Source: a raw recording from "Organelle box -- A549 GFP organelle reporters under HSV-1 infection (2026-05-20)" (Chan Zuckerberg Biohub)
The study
Live A549 human lung adenocarcinoma cells, each well carrying one GFP-tagged organelle marker, were left uninfected or given mCherry-tagged herpes simplex virus 1 (HSV-1) at MOI 3 and imaged on a spinning-disk confocal.

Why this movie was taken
It is one of 14 infected fields of well C4; 9 uninfected fields of well D4 are the control. Nobody chose it for what it shows. Four panels of one field: top left, GFP-tagged EEA1 (early endosomes), archive's maximum projection, which may not span the cells' whole depth; top right, label-free phase reconstructed from brightfield, one plane; bottom left, viral mCherry, which fills infected cells, one plane; bottom right, Hoechst (DNA), one plane. Eight frames, at 0, 3, 6, 9, 12, 15, 18 and 21 h after virus was added; 0.349 µm per pixel. Frames 4 and 5 had no cells in focus and are black (whether counting starts at 0 or 1 is not stated). Cells can move, divide or detach unseen between frames. Fluorescence is shown at fixed contrast with gamma 0.7; the brightest parts can saturate. Bleaching, drift and focus are uncorrected. Fields of one well may overlap and are not independent replicates.

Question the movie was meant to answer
Do the EEA1 signal, cell shape, viral mCherry and nuclear DNA stain change over 21 h after HSV-1 is added, and if so when and in which cells?

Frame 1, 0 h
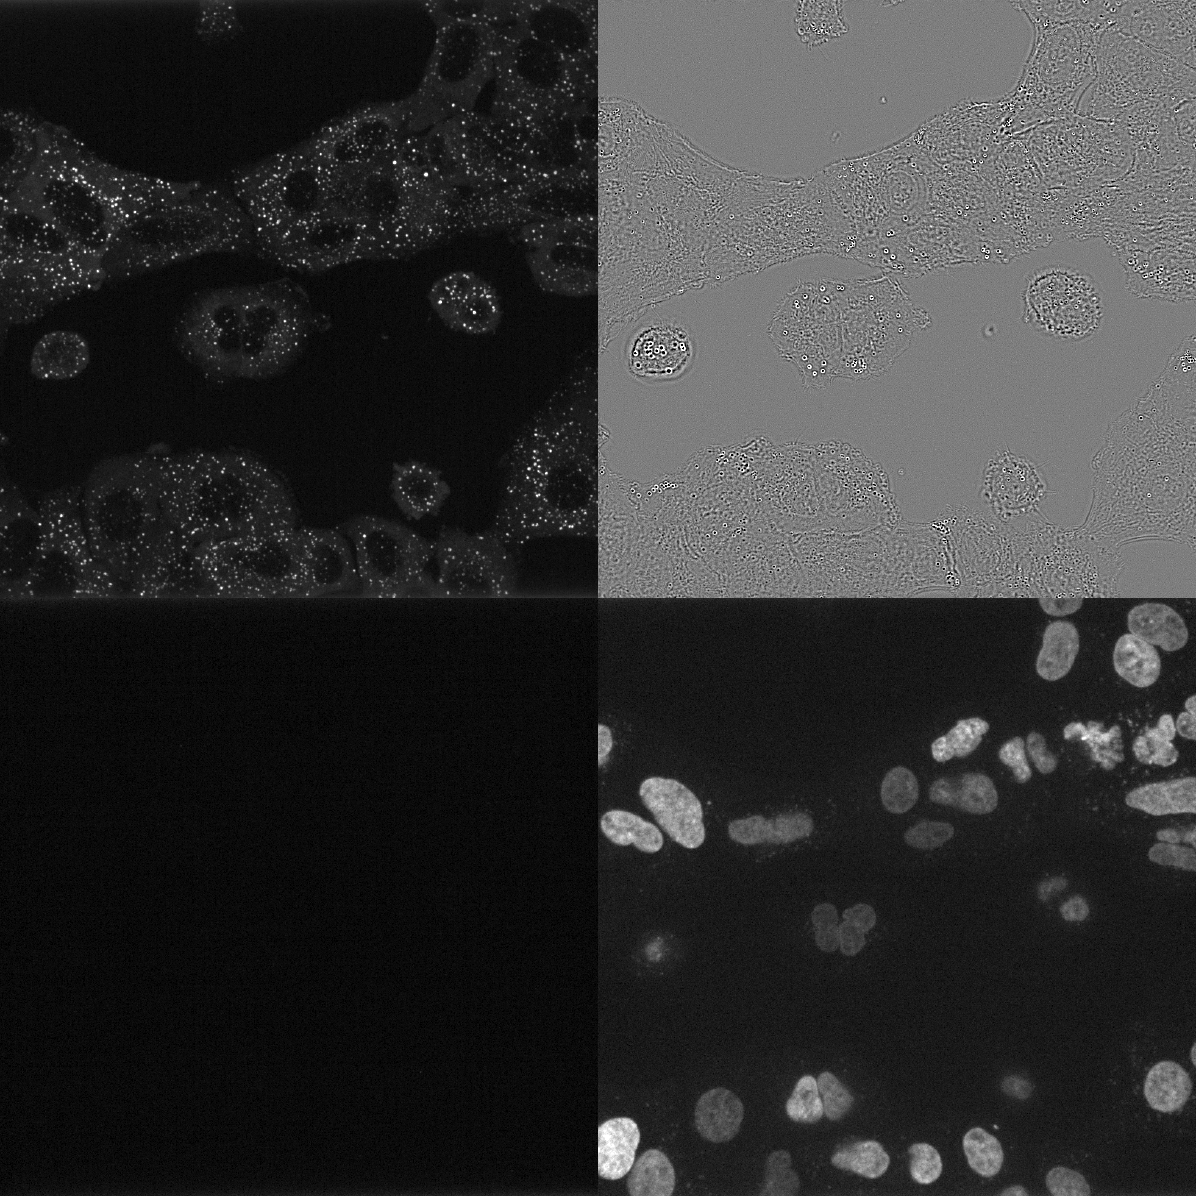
These A549 cells are lung epithelial cells that grow as cohesive sheets, and EEA1 marks their early endosomes, the first sorting stations for internalized cargo. From other work, EEA1 binds Rab5 and the lipid PI3P on endosome membranes and tethers vesicles before they fuse, while a soluble pool stays in the cytosol. Both pools probably show here: discrete puncta are scattered through every cell over a faint cytoplasmic haze, and the nuclei are excluded as dark ovals.

HSV-1 enters by fusing at the surface or after endocytosis, depending on cell type, then delivers its DNA to the nucleus. Viral mCherry therefore reports gene expression after entry, not virus binding. The experiment asks whether that takeover alters endosomes, cell shape and chromatin.

At 0 h no cell shows mCherry, as expected before expression. Most cells are flat and spread in sheets with smooth, taut free edges, and many nuclei are smooth ovals with textured chromatin. The population is not uniform, though: several nuclei are lobed or irregular, the isolated spread cell holds a cluster of nuclear lobes, and a few cells are rounded with small, dim or out-of-plane DNA. These features precede any viral effect, so later rounding or odd nuclei cannot automatically be blamed on HSV-1.

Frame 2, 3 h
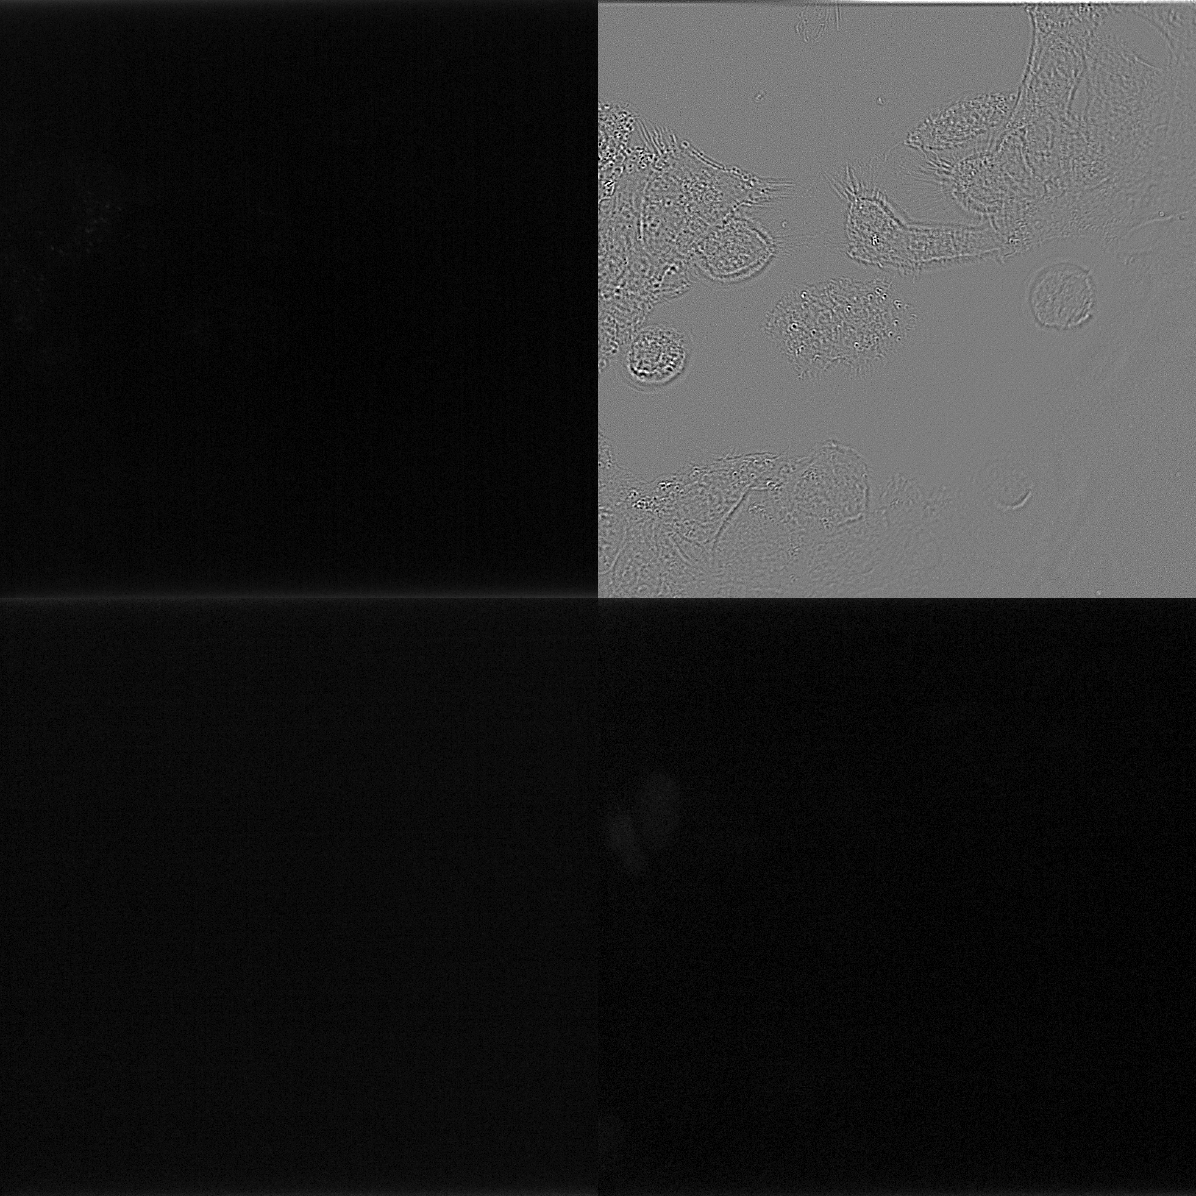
The epithelial sheet is pulling in and coming apart, while most of its cells stay attached. In the upper sheet, the cells that bridged the left and right groups at 0 h have separated and narrowed. Their smooth, taut edges are now ragged, with fine spikes probably marking retraction fibres: membrane tethers left on old adhesions as the cell body withdraws. This suggests actomyosin contraction outpacing weakened cell–cell and substrate adhesion. The isolated spread cell keeps roughly its footprint, so the response is uneven.

Uninfected fields stay spread at 3 h under the same imaging, while two other infected fields also lose cover, so culture time or illumination alone is an unlikely cause. HSV-1 is the obvious candidate, but contact with the inoculum could do the same, and whether the uninfected well received a mock inoculum is not stated.

EEA1 and Hoechst have almost vanished together, although cells remain. Only two faint nuclei and a few puncta persist at the left, while phase blurs toward the lower right. Focus loss explains this, because neighbouring infected fields in focus at 3 h keep bright endosomes and nuclei. One of those fields already holds two very faintly mCherry-positive cells, so the absence of mCherry here cannot show that viral expression has not begun.

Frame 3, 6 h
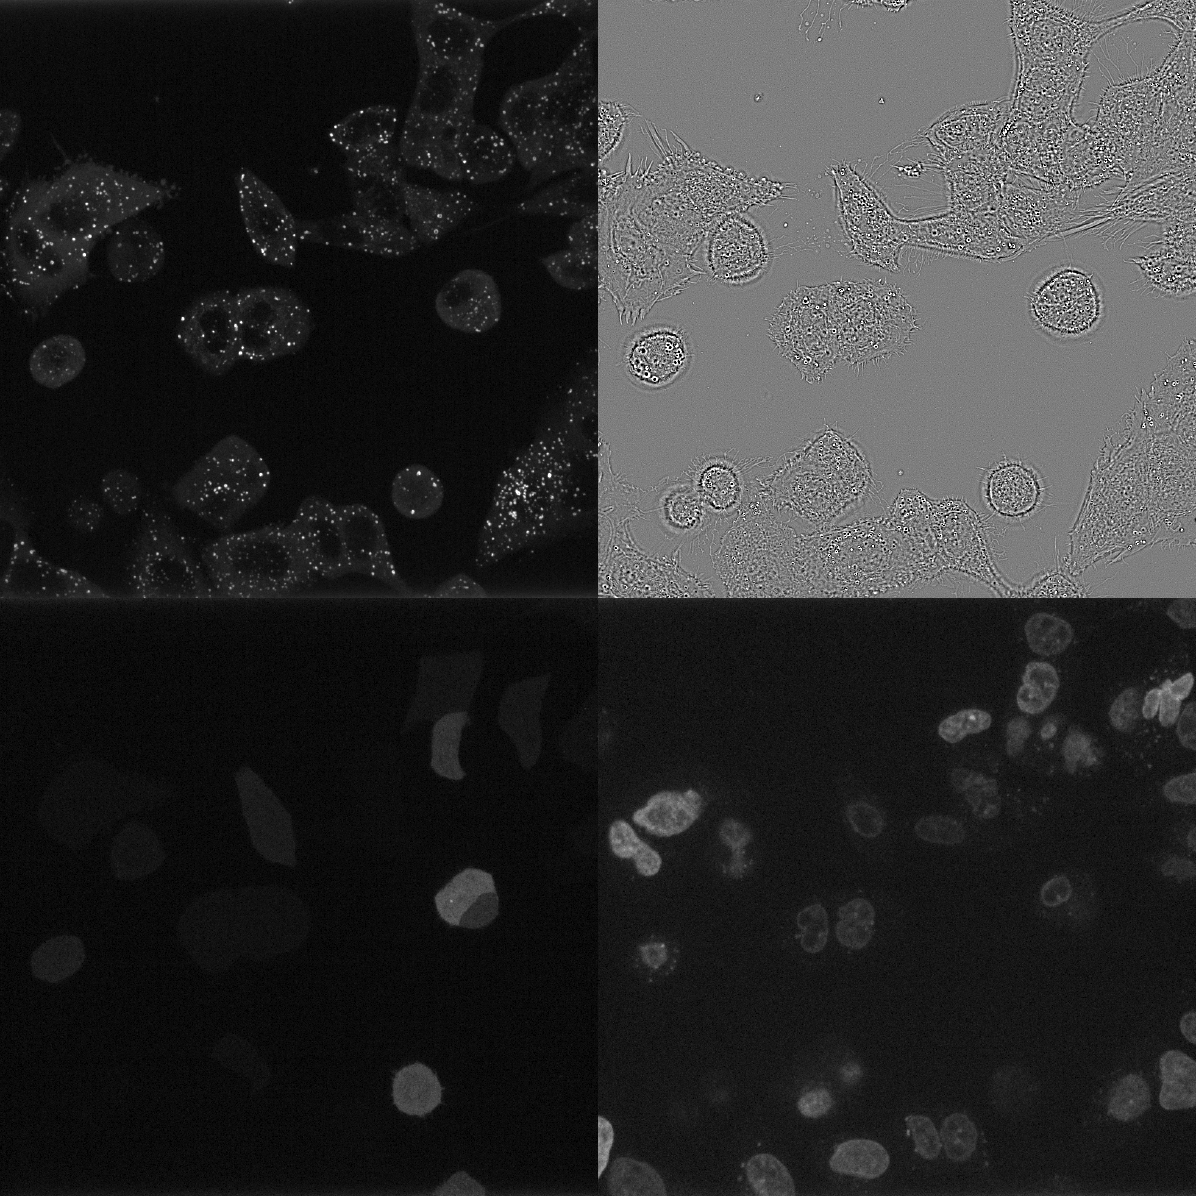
Some cells have begun expressing viral genes, so HSV-1 has entered, reached their nuclei and started making protein, but unevenly. mCherry is strongest in two rounded sites and one upper-sheet cell, weak in several others, including the isolated cell, and undetectable in many neighbours. In other cells infected at similar dose, onset also varied by more than 3 h [PMC5671993]; virus dose, entry time or cell state could explain it. The right-hand rounded site is probably two touching cells, since mCherry changes level at a sharp border. Both bright sites were already compact at 0 h, and two cells at lower left have newly rounded with no detectable mCherry, so rounding does not simply follow reporter expression.

Early endosomes survive but thin out: EEA1 puncta fall from about 63 to 50 per 1,000 µm² of cell, while uninfected fields lose none. Puncta persist in mCherry-positive and negative cells, and the densest cluster lies in a flat lower-right cell without detectable mCherry.

Nuclear DNA stain has dimmed by about two-thirds since 0 h, against about a quarter in uninfected fields, so host chromatin may already be loosening or dispersing, though focus contributes. Hoechst outlines a few nuclei with dim interiors, including that of the elongated mCherry-positive cell. In other work, expanding viral replication compartments push chromatin to the rim; here that is only a possibility, given the single plane and odd nuclei before infection.

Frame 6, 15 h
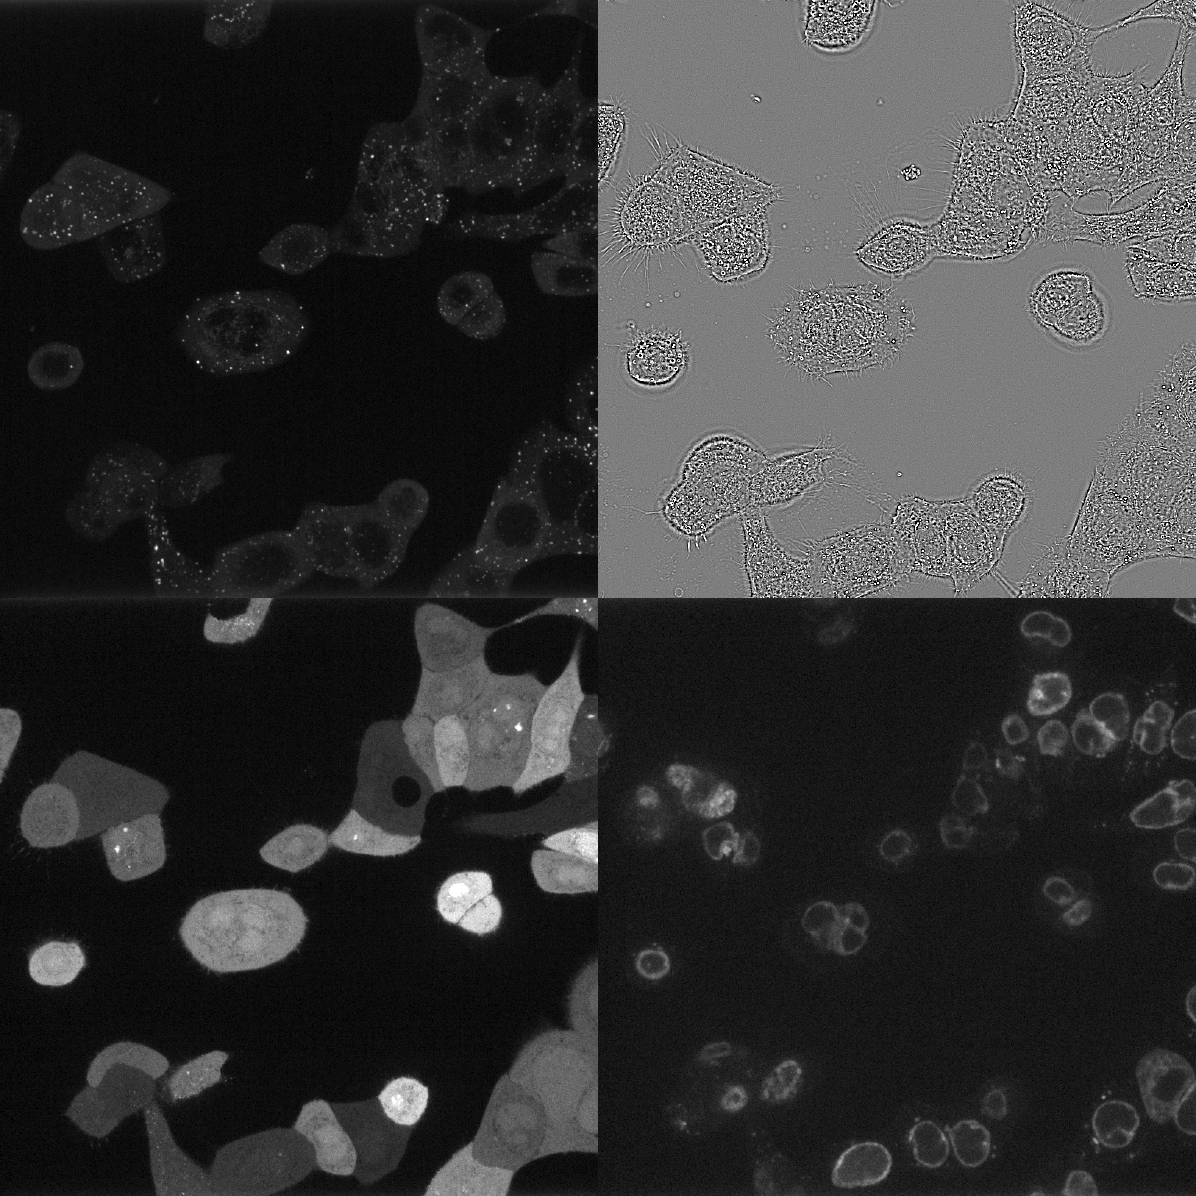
Viral gene expression has spread to nearly every cell, and most nuclei are being remodelled. mCherry is still graded between touching cells, but the isolated cell, barely positive at 6 h, is now bright. The rounded pair remains among the brightest, and a clear seam now supports its being two cells.

Hoechst shows thin shells around dim interiors, including the isolated cell's lobes and the lower sheet's smooth nuclei; one small lower-left nucleus already has a patchy rim. Nuclei in uninfected fields stay textured throughout. This strengthens the earlier interpretation: replication compartments have probably expanded and pushed host chromatin to the envelope, as seen with a viral ICP4 marker in other cells [PMC6832731]. No viral DNA or protein marker confirms it here, and the unseen 9 and 12 h points hide its timing.

Early endosomes are losing EEA1 or becoming fewer: puncta are down to about 35 per 1,000 µm² of cell, near half the 0 h density, and dimmer, with very few in the small rounded cell at far left. Uninfected fields imaged the same way keep 72–81, so bleaching is a poor explanation. The EEA1 haze falls far less, so EEA1 may be leaving membranes rather than simply running out; thicker, contracted cells could still hide some puncta. The elongated cell has shortened, and the left and lower-left groups have retracted further, yet most cells stay attached, so this remodelling does not require detachment.

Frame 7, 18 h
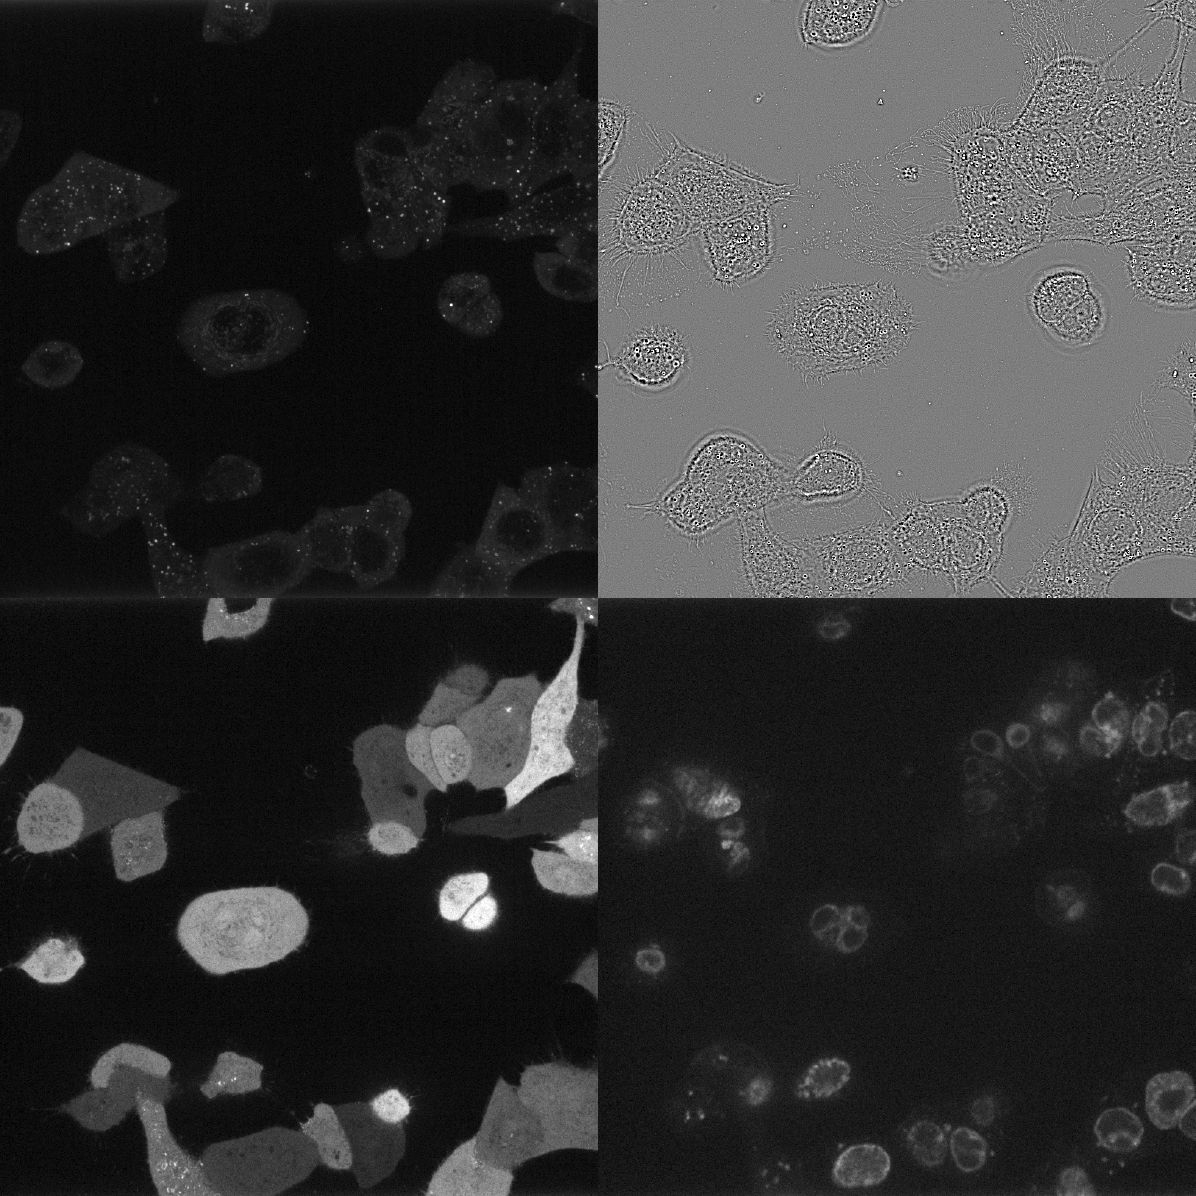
Retraction now reaches margins that had still held at 15 h, pulling them toward the remaining cell–cell contacts. The top of the upper sheet has withdrawn and rounded, leaving a fan of retraction fibres, and the lower-right sheet has lost about a fifth of its area behind new fibres. Loosened adhesion under continuing actomyosin tension would explain both. The isolated cell keeps its footprint.

The lens-shaped cell beside the upper sheet has been drawn inward, leaving a fibre trail. It is now a small round body about 14 µm across with blurred concentric fringes, a few EEA1 puncta and only a faint, diffuse mCherry glow. That look favours a cell that has rounded up and lifted out of the imaging plane; leakage through a damaged membrane remains possible but is not shown.

Viral protein is still accumulating in some cells: the elongated cell in the upper sheet and the stalk-like cell at lower left brightened, and the weak cell at the upper sheet's left edge rose by about half. Other weak cells, in the left group and lower sheet, did not change. Hoechst rims persist, and the small lower-left nucleus, already patchy, now shows distinct beads, consistent with marginated chromatin breaking up. EEA1 puncta have thinned further, to about 24 per 1,000 µm² against 75–83 in uninfected fields, so many endosomes are losing their EEA1 signal although some outlast the shape change.

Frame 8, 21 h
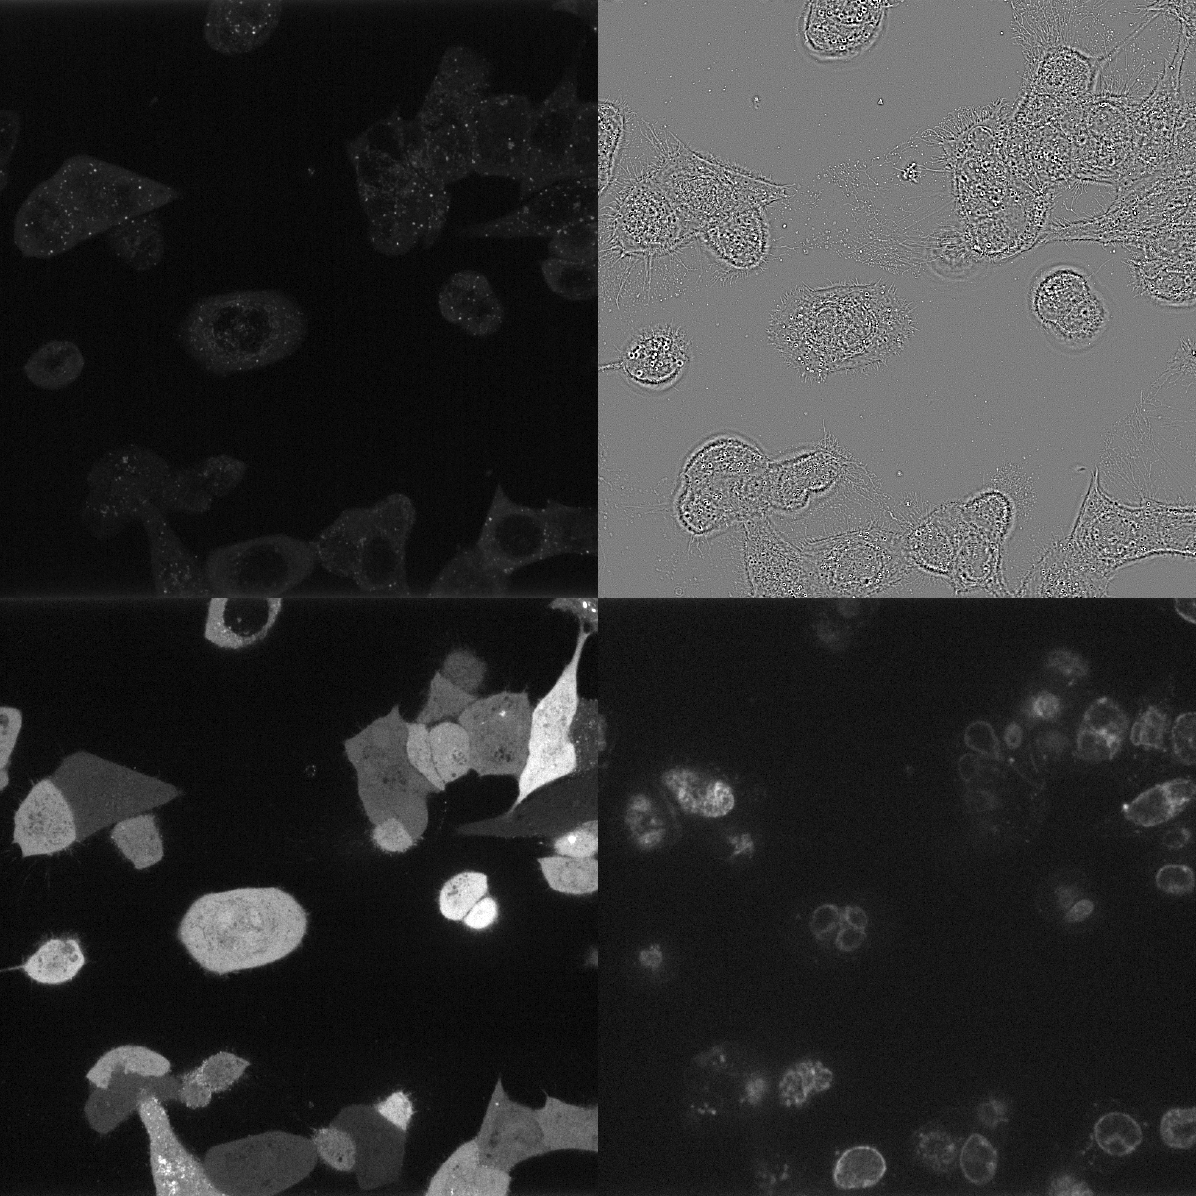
Most infected cells are still attached and holding viral protein at 21 h, so they have not broken down en masse, but contraction continues locally. The lower-right sheet has pulled back most, losing about another quarter of its area, its free edge drawn into concave arcs between anchored points, as expected of tension acting on a few remaining adhesions. The upper sheet barely shrinks: its left cell has become angular at the margin while the gap below the sheet widens. The isolated cell still keeps its footprint. Uninfected sheets are by contrast still spread and largely closed.

Chromatin now diverges between cells. The small lower-left cell has become bilobed, and its beaded nuclear rim is now coarse patches across an indented nucleus; the far-left rounded cell's ring is a compact clump, and dark, vacuole-like spaces interrupt its mCherry. Advanced damage is likely, though a shifted plane could contribute. Many other nuclei remain thin shells.

The round body beside the upper sheet regained no mCherry and has lost its EEA1 puncta, but phase still shows it as a blurred, ringed sphere. It could be dead or simply above the imaging plane.

EEA1 puncta are down to about 20 per 1,000 µm², a third of the 0 h density, and are sparsest in the left group and lower sheets, though some persist in the rounded pair. Uninfected fields hold 77–82 at 21 h, so bleaching alone does not explain the loss.

